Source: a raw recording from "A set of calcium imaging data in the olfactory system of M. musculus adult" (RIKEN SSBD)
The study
Two-photon GCaMP imaging of sensory neuron cell bodies, their axon terminals in glomeruli, and mitral/tufted cells in living mice. The collection compares activity during nasal airflow (natural breathing, artificial sniffing or continuous flow) and during odors at several dilutions.

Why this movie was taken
It is one recording of an odor series. A tracheotomized mouse expresses GCaMP3 (brighter when calcium rises) in olfactory bulb mitral/tufted cells, inferred to be dendrites in glomeruli. Odor: butyric acid 1:100 (inferred from the label) for 12 s; onset was not recorded and is inferred at about 55 s from other sampled trials, so offset would be near 67 s. Artificial sniffing, about one cycle per 0.6 s (inferred). Both panels show the same 453 x 24 µm strip, 0.66 µm per pixel, enlarged 3x. Top: fluorescence, fixed contrast. Bottom: dF/F against the 48-53 s mean, blurred 4 µm: black no change, red +30%, yellow +80%, white +150% or more, blue -25%, cyan -50%. 272 frames, 0.103 s apart, each the mean of 3 scans, covering 48.0-75.8 s of 81 s. No motion or bleaching correction; detector offset not subtracted.

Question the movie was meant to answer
Does mitral/tufted calcium signal change around the odor period or with the sniff cycle, and if so where, when and in which direction?

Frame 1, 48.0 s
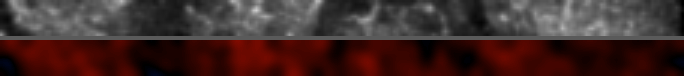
The strip crosses the glomerular layer of the olfactory bulb, where mitral and tufted cells probably spread their dendritic tufts. GCaMP3 fills several patches of fine, branching neuropil, likely separate glomeruli or parts of them, divided by dim gaps that probably hold unlabelled juxtaglomerular cells, other processes or vessels.

From other work, each glomerulus collects axons from sensory neurons expressing one receptor type. Their glutamate depolarizes the tufts directly and through external tufted cells, calcium enters through voltage-gated channels and NMDA receptors, and local interneurons inhibit both the axon terminals and the tufts. Airflow alone can drive this circuit, because sensory neurons also respond to mechanical stimulation. With the trachea opened, the experimenter sets the nasal airflow, so sniff-driven activity can be separated from what butyric acid adds. Glomeruli may be excited, suppressed or unaffected.

The odor is not expected until about 55 s, so the tufts should now be in their pre-odor state. Calcium signal is modestly above the 48–53 s mean across most of the neuropil, including the tuft in the close-up, and near that mean in much of the dim gaps. This shared elevation could be one phase of a sniff-locked rhythm, but a single frame cannot exclude slow drift, bleaching or a focus shift.

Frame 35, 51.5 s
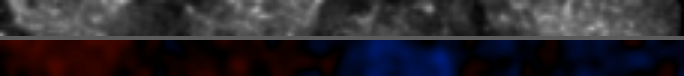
The tufts are pulsing in a steady rhythm before any odor is expected. In every patch, calcium signal rises and falls about once per 0.6 s, the inferred artificial sniff, over some six cycles. The swing from trough to crest averages about 15% in the endmost dense patch, 11% in the far dense patch and 9% in the punctum and central patches, and is smaller in the dim gaps. Probably each airflow pulse mechanically excites sensory neurons, whose axons release glutamate onto the tufts; respiration-locked bulb activity in other work comes mainly from this mechanosensitivity (PMC8007577). The note-opening elevation at 48.0 s was therefore one crest.

Slower changes ride on the rhythm. The central patch sinks after 50.4 s, with crests just below its mean and troughs near 9% under, while the endmost dense patch crests 9–11% above its mean. Separate glomeruli can differ in this way because each follows its own input and local inhibition.

The branches hold position, so sideways movement does not make the rhythm. Small pulsations in depth could still contribute, and no airflow trace confirms the cause.

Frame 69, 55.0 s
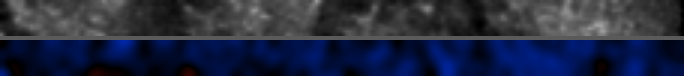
The tufts keep pulsing once per 0.6 s, with no odor response by the inferred onset. Crests come near 51.6, 52.2, 52.8, 53.4, 54.1 and 54.6 s, and the shared low at 55.0 s, about 5–8% below the mean in the patches, is another trough of the same size as those before it. The dips seen at 52.5 and 54.4 s are troughs too. A rhythm this regular, in every patch at nearly the same time, fits airflow-driven input renewed with each sniff.

The central patch returns to crests about 3–8% above its mean, so its earlier sag was passing and needs no lasting change of drive or inhibition in that glomerulus.

The strong local gains at 53.1–53.3 s are brain movement, not calcium entry: the processes slide by roughly half a micrometre, gains lie beside losses, and the original branches return by 53.4 s. A breath or body movement may have caused it.

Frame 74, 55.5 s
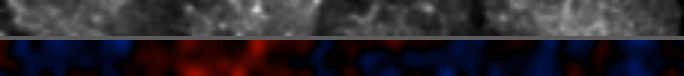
The tufts complete one more sniff-length pulse, then part of the strip departs from the rhythm. Calcium signal swings from the trough at 55.0 s to a crest 4–8% above the mean at 55.2–55.3 s and back to near the mean by 55.4 s. The endmost dense patch crests slightly ahead of the far dense patch, so airflow-driven input may reach glomeruli with small delays, although one cycle sampled every 0.1 s cannot establish the order. The timing and size match the preceding cycles, so this is still probably the airflow rhythm.

At 55.5 s the next trough is due, and most patches are indeed slightly below their means. The punctum patch instead rises, to about 6% on average and nearly 20% in its brightest spots, with a smaller gain in the adjoining dim zone. No earlier cycle lifted it at this phase, so it may be the first odor-driven glutamate arriving; a single sample cannot show that it lasts.

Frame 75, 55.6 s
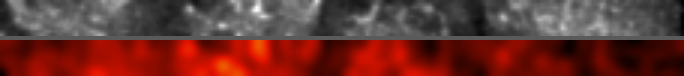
Calcium signal now rises in tufts across the whole strip within 0.1 s, starting from a sniff trough. The punctum patch, already up at 55.5 s, is highest at about 25% above its mean, with spots above 40%. The central and endmost dense patches go from slightly below their means to nearly 20% above, while the far dense patch gains least, about 11%. This single step is larger than any whole pre-odor pulse, and it comes when the airflow rhythm is due to rise, so the first odor-laden sniff is the likeliest cause: butyric acid would add sensory input to the airflow drive, and external tufted cells could spread the depolarization within each glomerulus. The earlier gain in the punctum patch would fit a better-matched receptor, but this is a guess.

GCaMP3 can begin rising this fast. The dim gaps gain 10–19%, perhaps from out-of-focus dendrites, and a ring of neurites in the central patch stands out more as it brightens. The branches do not shift sideways, so movement is not needed to explain the rise, though a slight refocus cannot be excluded. Persistence, or repetition with sniffs, would confirm a response.

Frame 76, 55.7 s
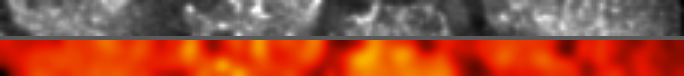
The tufts keep gaining calcium for a second consecutive step, and every patch now takes part. The central patch climbs most, from about 20% to roughly 46% above its mean, overtaking the punctum patch, which reaches about 41%. The endmost dense patch reaches nearly 40%. The far dense patch, which lagged, now rises to about 31%.

This is several times the pre-odor sniff pulses, and the ring of neurites stays in place as it brightens, so calcium entry is much likelier than refocusing. Probably an odor-laden sniff is releasing glutamate onto many tufts; 1:100 butyric acid may be strong enough to recruit poorly matched receptors too. The central patch's faster climb weakens my guess that the punctum patch has the best-matched receptor.

The gaps rise too, generally less, perhaps through out-of-focus dendrites. Whether this outlasts one sniff is still unknown.

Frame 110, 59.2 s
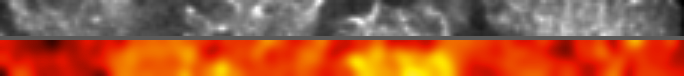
The tufts now sustain a calcium response that outlasts several sniffs, making odor-driven excitation the likeliest cause. It builds over two sniffs: calcium signal pauses near 55.9 s, at about 80% above the mean in the central patch, then a second pulse carries it to its peak near 56.5 s, about 110% there and 75–80% in the other patches. Input from successive sniffs therefore adds before the earlier calcium has cleared.

The response then fades although odor should still be flowing, with a 0.6 s ripple at every sniff. Averaged over a cycle, the central patch falls from about 100% to 70% by 59 s, while the endmost dense patch falls from about 66% to 34%, so its glomerulus keeps less of its drive. The value at 59.2 s is a trough. Receptor adaptation, interneuron inhibition of axon terminals and inhibition of the tufts could all produce this fading; the movie cannot separate them.

At 57.8–58.0 s a brief brain movement of about 1 µm distorts the branches and makes the dim gaps gain while tufts lose signal. Most of the pattern returns by 58.1 s, but the central processes look slightly refocused afterward, so levels across that moment are less certain. The fading starts before it.

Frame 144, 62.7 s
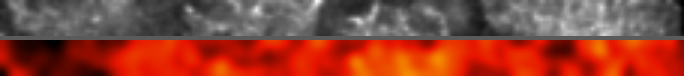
The tufts continue to lose calcium while odor should still be flowing, in a steady decline that each sniff interrupts with a pulse. The central patch's crests fall from about 77% above its mean at 59.4 s to 58% at 62.5 s, and its troughs from 59% to about 37%. The endmost dense patch drops lower, from crests near 40% to 27% and troughs near 24% to about 12%, without reaching its mean. The far dense patch fades as well, from crests near 55% to about 40%. At 62.7 s all patches are on the falling side of a pulse, not on a plateau.

Branches hold their places throughout, so movement does not drive this decline. Probably each glomerulus settles at its own balance between continuing sensory input and the adaptation and inhibition already discussed, with the endmost patch most strongly damped or most weakly driven. In other work, mitral cells lose about half of their peak response within 15 s of continuous odor (PMC5719977).

The dim zone beside the endmost patch stays about 34–45% up, so its signal is not simply blur from that patch. It may hold sparsely labelled or out-of-focus dendrites of another glomerulus, with its low baseline inflating the percentage.

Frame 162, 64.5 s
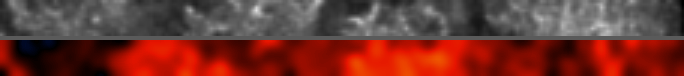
The tufts keep pulsing on top of their sustained odor response, with crests near 63.0, 63.6 and 64.2 s, one inferred sniff apart. Calcium signal in the central patch averages about 51% above its mean at each crest and 31–32% in the troughs between, a swing twice its pre-odor size. The endmost dense patch swings from 18–25% down to about 6–10%, and the far dense patch by a similar amount, from about 31% to 16%, cresting about 0.1 s later. Probably each airflow pulse delivers odor and mechanical drive together, and calcium is cleared only partly before the next sniff.

Branches stay in place, and the central swing has grown with odor, so tissue pulsation alone is unlikely to make the rhythm, although it may add to it and to the smaller pulsing of the dim gaps.

The central crests now hold steady, while those of the punctum patch shrink from about 41% to 34% and those of the endmost patch from 25% to 18%. Adaptation or inhibition therefore still seems to be growing in those glomeruli.

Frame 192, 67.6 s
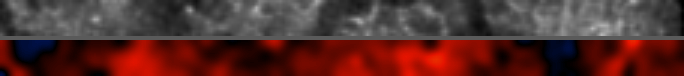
The tufts hold a nearly steady odor response through five more sniffs, then begin to lose it just after 67.3 s. The central patch crests at about 45–49% above its mean near 64.8, 65.4, 66.1, 66.6 and 67.3 s, with troughs of 26–31%. The punctum patch pulses with it between about 15% and 30%, and the endmost dense patch between about 3% and 17%. After a fast early fading, these glomeruli have almost reached a balance in which each odor-laden sniff replaces the calcium cleared since the last.

From the crest at 67.3 s, calcium signal falls without pausing. By 67.6 s the central patch is near 21% and the punctum patch near 9%, both lower than any trough since the odor response began. Small parts of both dense end patches slip just below their means. The fall begins about 12 s after the rise, matching the odor period, so probably odor is leaving the nose, glutamate release is waning and calcium is being cleared. A missing next crest would confirm it.

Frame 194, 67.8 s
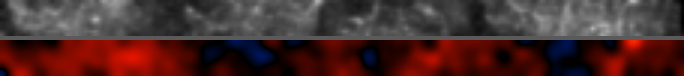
The central and punctum patches keep losing calcium, far below any trough of the odor response, which strengthens the case for odor offset. Over two consecutive steps the central patch falls from about 21% above its mean to 9%, with a small part just below. The punctum patch falls from about 9% to 2%, with spots nearly 10% under. Crests 0.6 s apart would put the next at about 67.8–67.9 s, yet these tufts skip it. Probably odor-driven glutamate release has ended and calcium is being cleared, perhaps with lingering inhibition.

The endmost dense patch, beside the raised dim zone, does rise on schedule, from about 6% to 15%. Its glomerulus probably still answers the airflow itself, or receives a last trace of odor. The far dense patch changes little.

These opposing changes argue against a global brightness loss. The ring in the central patch fades without shifting, as expected when the dendrites that brightened with calcium lose it.

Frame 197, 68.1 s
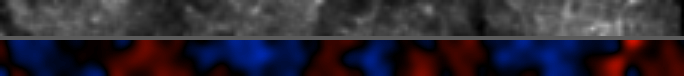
The tufts now lose calcium in nearly every patch, over three consecutive steps, bringing much of the neuropil to or just below its pre-odor mean. The endmost dense patch gives up its brief rise, falling from about 15% above its mean to slightly below, so that rise was probably one sniff-locked pulse with no sustained drive behind it. The punctum patch averages about 6% under, with spots near 15%; the central patch reaches its mean, and the far dense patch averages just below, with parts 10% or more under.

This wide fall fits odor offset: sensory glutamate release wanes and calcium is cleared. From the last odor crest, the central patch has lost its whole elevation in about 0.8 s. Sub-mean signal need not mean active suppression, because the mean includes airflow-driven activity and similar troughs preceded odor. Lingering inhibition or some bleaching could contribute.

Branches hold position, arguing against sideways movement. The raised dim zone falls too, but keeps about 8%. The next sniff crests will test offset.

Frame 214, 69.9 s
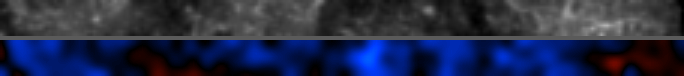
The tufts do not regain their odor-period crests, so the odor response has ended, as the inferred offset near 67 s predicts. What returns is a small airflow-like rhythm: the endmost dense patch crests at 68.4, 69.0 and 69.6 s and falls between to about 8–13% below its mean. Weaker pulses reach the punctum and far dense patches.

The central patch, which responded most strongly, does not recover this rhythm. It slides almost smoothly to about 14% below its mean, with its main process nearly 30% under, although it pulsed by about 9% per sniff before odor. The loss follows the dendrites that brightened most, and the branches stay within a fraction of a micrometre of their earlier position. In three repeat trials of the same strip these dendrites also end below their means and nearly stop pulsing, so a chance focus change is unlikely. Probably this glomerulus's sensory neurons or their axon terminals stay adapted or inhibited, so airflow no longer drives its tufts. Lingering tuft inhibition or an afterhyperpolarization could add to this.

A raised spot in the far dense patch stays fixed beside a small loss, suggesting slight local displacement.

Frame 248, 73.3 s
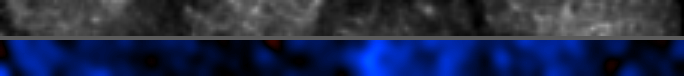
The tufts stay in their post-odor state, with only small sniff-length pulses for another 3.4 s, which further supports odor offset. The endmost dense patch keeps swinging by about 10% per sniff, with crests just below its mean, so airflow input continues. The punctum and far dense patches pulse more weakly, averaging about 5–10% under. This whole level drifts down slightly, which bleaching or a slow fall in resting calcium could explain.

The dim zone beside the endmost patch loses its last gain, passing from a few percent above its mean, with spots near 10%, to its mean by about 72 s. Its calcium is therefore the slowest to clear, or its input the slowest to end.

The central patch stays about 14–17% below its mean, nearly 30% in its main process, and remains almost free of the rhythm that its neighbours show. Loss of the pulses together with the lower level suggests that airflow-driven input to this glomerulus is still weakened. In other work, suppressed mitral/tufted calcium usually accompanies reduced glutamate input (PMC8059884), and prolonged odor leaves sensory neurons adapted at the periphery (PMC4585128). Either would outlast a brief afterhyperpolarization. Inhibition cannot be excluded.

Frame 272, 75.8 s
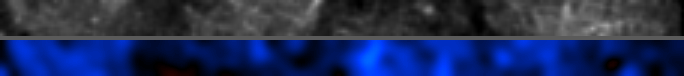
The tufts show no odor-like rebound, but the small rhythm continues around a level slightly below the pre-odor mean. Calcium signal in the endmost dense patch falls to about 15–16% below its mean at 74.2, 74.8 and 75.3 s and crests about 5–7% below at 74.4 and 75.0 s; the punctum and far dense patches follow with smaller pulses. The spacing is one inferred sniff, so airflow alone probably still drives these tufts, although tissue pulsation could contribute.

The deficit is not just a low sniff phase, because most of the neuropil stays below its mean even at the crests; bleaching, reduced input or lingering inhibition remains possible. The central patch holds about 16% under its mean and barely pulses, so the glomerulus that odor drove hardest has still not recovered its airflow response more than 8 s after odor.

Overall, calcium rose in every patch around the inferred odor period, most in the central one, then faded and fell near inferred offset, with weaker sniff-length pulses before and after in all but the central patch, which lost them after odor.

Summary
Sensory axons release glutamate onto mitral/tufted tufts within glomeruli. The tufts depolarize and admit calcium, while local interneurons restrain both axons and tufts. Before odor (48–55.4 s), GCaMP3 shows every patch pulsing once per 0.6 s, by about 9–15% from trough to crest, probably as each sniff mechanically drives sensory neurons. From 55.5 s calcium rises in every patch. It builds over two sniffs to a peak near 56.5 s, about 110% above the mean in the central patch and 75–80% in the others.

The response then fades unequally while odor should still flow. By 66 s the central patch averages about 41% and the endmost dense patch about 10%. A pulse rides on it at every sniff, doubled in the central patch to about 20%. After the crest at 67.3 s calcium falls, reaching or passing below the mean in most patches by 68.1 s. Small pulses continue to 75.8 s, but hardly in the central patch, which stays about 16% below its mean. Brief brain movements at 53.2 and 57.8–58.0 s are not calcium changes.

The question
The movie answers it well. Around the inferred odor period calcium rises in all patches, most and longest in the central one (55.5–67.3 s), then falls. Three repeat trials of the same strip show the same pattern, so odor is very likely the cause, although its onset was not recorded.

Signal also follows the inferred sniff cycle in all patches before and during odor, and in all but the central patch after it. Tissue pulsation cannot be the whole cause, because the rhythm grows with odor and nearly vanishes in the central patch afterward while its neighbours keep it. No airflow trace exists to confirm the link. No patch is suppressed during odor. Afterward signal ends below the pre-odor mean, clearly in the central patch; elsewhere bleaching could explain much of it.

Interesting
Odor shifts the timing of the sniff pulses. Before odor, the far dense patch crests within about 10 ms of the punctum patch; during odor it crests about 75 ms later, and afterward the two nearly realign. The three repeat trials agree (70–85 ms during odor). Glomeruli could thus carry odor information in sniff phase, perhaps because odor-driven input arrives at different delays from mechanical input. My confidence in the shift is high, in its cause low. Axon-terminal imaging with recorded airflow would show whether the delay starts in the nose or the bulb.

The strongest responder loses its airflow rhythm. Central pulses drop from about 9% before odor to 1–2% afterward, while the endmost patch keeps about two thirds of its swing; repeats agree. Adapted sensory neurons may answer airflow less, but terminal or tuft inhibition could also do this. Confidence in the effect is high, in the cause low. Longer recordings, axon-terminal imaging and local GABA-B blockade would separate these.

Glomeruli fade at different rates. From 56.8 to 66 s the endmost patch keeps about 15% of its response, the central patch and the neighbouring dim zone about 40%, and repeats give similar values. The difference is real, but receptor affinity, adaptation and inhibition remain open. The dim zone may hold sparsely labelled dendrites of another glomerulus; a z-stack with labelled borders would test that. The punctum patch's early rise at 55.5 s is less telling, because the central patch starts first or together with it in the repeats.

